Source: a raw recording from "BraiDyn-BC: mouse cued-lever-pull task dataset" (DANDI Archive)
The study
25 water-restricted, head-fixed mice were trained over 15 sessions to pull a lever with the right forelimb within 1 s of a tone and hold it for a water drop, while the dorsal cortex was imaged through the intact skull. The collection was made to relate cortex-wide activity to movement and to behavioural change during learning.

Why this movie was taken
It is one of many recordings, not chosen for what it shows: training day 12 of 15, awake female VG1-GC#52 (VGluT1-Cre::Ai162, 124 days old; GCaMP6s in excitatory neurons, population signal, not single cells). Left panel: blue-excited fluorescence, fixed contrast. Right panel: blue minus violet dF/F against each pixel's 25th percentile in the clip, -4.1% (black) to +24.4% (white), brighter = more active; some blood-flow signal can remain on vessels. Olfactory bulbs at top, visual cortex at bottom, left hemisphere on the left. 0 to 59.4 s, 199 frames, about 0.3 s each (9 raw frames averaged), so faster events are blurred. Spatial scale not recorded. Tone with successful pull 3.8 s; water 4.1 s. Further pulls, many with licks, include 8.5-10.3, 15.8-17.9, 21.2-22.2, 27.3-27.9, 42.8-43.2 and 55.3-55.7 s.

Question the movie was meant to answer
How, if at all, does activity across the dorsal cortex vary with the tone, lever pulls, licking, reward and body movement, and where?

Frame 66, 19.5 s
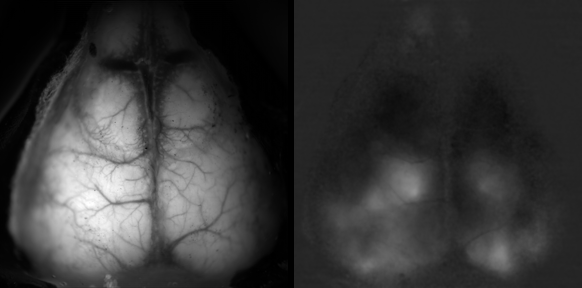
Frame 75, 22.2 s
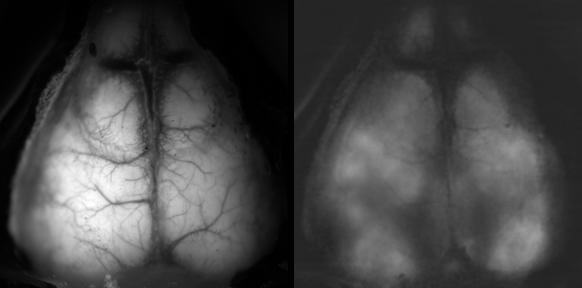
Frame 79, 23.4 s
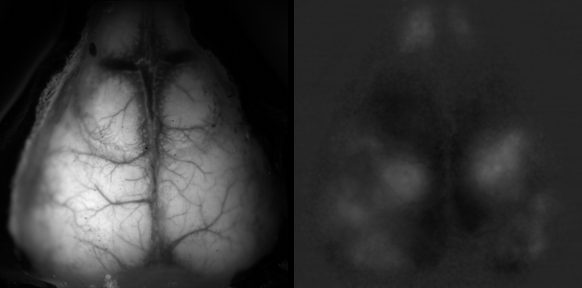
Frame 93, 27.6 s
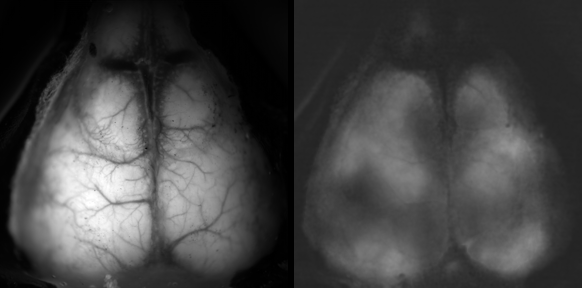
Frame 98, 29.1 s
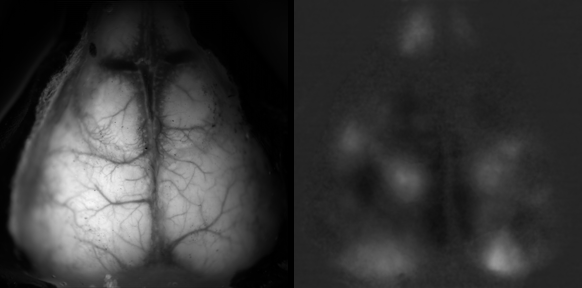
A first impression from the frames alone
Pinpoint bilateral somatosensory foci recur at a fixed site and outlast the surrounding limb cortex. Seen: a tiny focus sits at what looks like the same left site at 19.5, 20.1, 27.0 and 30.3 s. A near-mirror right partner is visible at 19.5 and 30.3 s. At 30.3 s almost all the surrounding cortex is at or below baseline, so this is not just the top of a broad patch. The notes mention the foci singly but not that the site is fixed and symmetric. Known: trunk and tail representations lie at the posteromedial end of the body map. Guess: a small axial module, such as tail or lower trunk, keeps receiving input or firing after the limb map shuts down. A persistently active cell cluster, or a locally clearer patch of bone, could also explain it, though bone clarity alone should not make it outlast its surroundings.

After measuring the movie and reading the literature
Paired tiny cortical spots briefly outlast surrounding activity
In one mouse, and more weakly in a second, two small spots at nearly mirror positions in the probable hindlimb and trunk touch area of the two brain halves stayed brighter than their surroundings for about a second while those surroundings went quiet.

What the spots represent could not be tested: there was no touch mapping, body video, full-rate trace, true violet channel or second task session of this mouse. What follows is about what is seen.

As the limb cortex quietens around 30 s, two small bright points remain, one per hemisphere, at the posteromedial edge of what is by position the hindlimb/trunk field. In frames 100-102 they are the two strongest compact sources in the analysed cortex, with half-radius about 5 pixels, perhaps 0.4 mm across. A search blind to the site ranks these frames first to third in the movie. Each point's best match in the opposite hemisphere is the other (r 0.84-0.88). Their local excess correlates 0.81, against at most 0.26 after time shifts, and 0.72 without the two clear episodes. Many mirror-image sites are also well correlated, though.

Outlasting is real but rare. The left surround falls from +0.3 to -2.2% while the left spot stays 2.5 to 0.9% and the right 1.5 to 0.5% above their usual excess. Strictly, this is 1 of 13 declines of local activity; a second, near 19.5 s, leaves the pair while the surround is still active. At 27.0 s only the left spot is present, weakly. So it is not a regular aftermath of movement.

One of five other movies shows a similar event. In a second trained mouse a pair at nearly the same place stays 0.3-2.3% above a surround falling from about +6 to -2.6%. It is weaker, was found post hoc, and is one event. The first mouse at rest shows no pair, and no homologous pair was among those listed for the remaining three movies.

Artefacts fit poorly. The foci are in blue light alone and not in the implied violet signal, although the right one is modest in blue. Fixed gain or slower decay leaves most of the excess. Nine-frame averaging cannot create mirrored spots but could merge brief events. Mirror pairs of similar raw size occur elsewhere in other movies, though none is as far above its frame's variation.

Tail, lower trunk or perineum is a reasonable guess from established rodent somatotopy, but part of the hindlimb is equally open, and so is whether input or local firing persists.

The source passages read report region traces and averaged maps, not such foci. The nearest opened paper, PMC7026117, describes spontaneous bilateral motifs in limb cortex. What is left is a pinpoint pair that can outlive its surround: a fine-grained case of a known kind.

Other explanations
1. Residual blood flow, about 5%. Against: in frames 99-103 relative to nearby frames blue alone shows 6.2 SD left and 2.6 SD right; implied violet -0.1 and -0.7 SD. For: violet was only inferred from 8-bit panels; fine vessels pass near the right spot, which is the weaker in blue.
2. Clearer bone or fixed gain, about 5%. Against: scaling the ring leaves 2.1-2.7% left and 1.2-1.5% right at frames 100-102, and the patch would have to be mirrored.
3. Slower local decay of the same activity, about 10%. Against: an added exponential lag barely helps (left residual SD 0.66 to 0.61; right 0.461 to 0.459) and most declines leave no spot. A decay that is slow only after strong firing is not excluded.
4. Epileptiform events of GCaMP6 mice, under 5%: those are large, brief, periodic and broad (PMC5604087); these are small, slow and rare.
5. Processing, under 3%. Averaging 9 frames blurs time and cannot make a symmetric spot; it could merge brief repeated events into one apparent 1 s glow. The 25th-percentile baseline adds only a fixed offset per pixel and the excess is over the clip median. Violet subtraction did not make it, since blue alone shows it. The 59 s excerpt does limit how often it can be said to occur.
6. Chance mirror pairs, about 5%: other movies hold mirror pairs of similar raw amplitude at other sites (up to 1.28 against 1.20), though none above 5.7 SD against 7.0.

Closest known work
Nearest: PMC7026117 (opened, passages): spontaneous bilateral sensory motifs in limb and barrel cortex. Same: spontaneous, bilateral, limb S1. Differs: regional motifs; no fixed pinpoint pair outlasting its surround in the passages read. What is left as new is only that last feature.
PMC6814845 (opened, passages): hindlimb stimulation gives a contralateral response and a slightly delayed homotopic one. Differs: anaesthetised, evoked, spreads outward.
PMC5328594 (opened, passages): spike-triggered bilateral cortical maps, with hindlimb and trunk regions. Differs: region-level, no such focus.
PMC5604087 (opened, passages): bilateral epileptiform events in GCaMP6 lines. Differs: brief, large, periodic.
PMC12307678 (source, opened in part): see above.
PMC6608481 and PMC6768091 (tried, not in the open collection): leads only.

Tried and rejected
Gain-only and slow-decay accounts: poor fits. Vessel or violet source: not supported. Idea that the focus follows every movement bout: rejected. First reciprocal-seed search was not used as a count: many pairs were vessel-shaped and the main pair came third. My earlier count of 0 of 5 repeats came from picking frames by eye and was replaced after a site-blind search. One script failed, one paper id was mistyped. Ten searches of titles and abstracts found no report of this pattern.

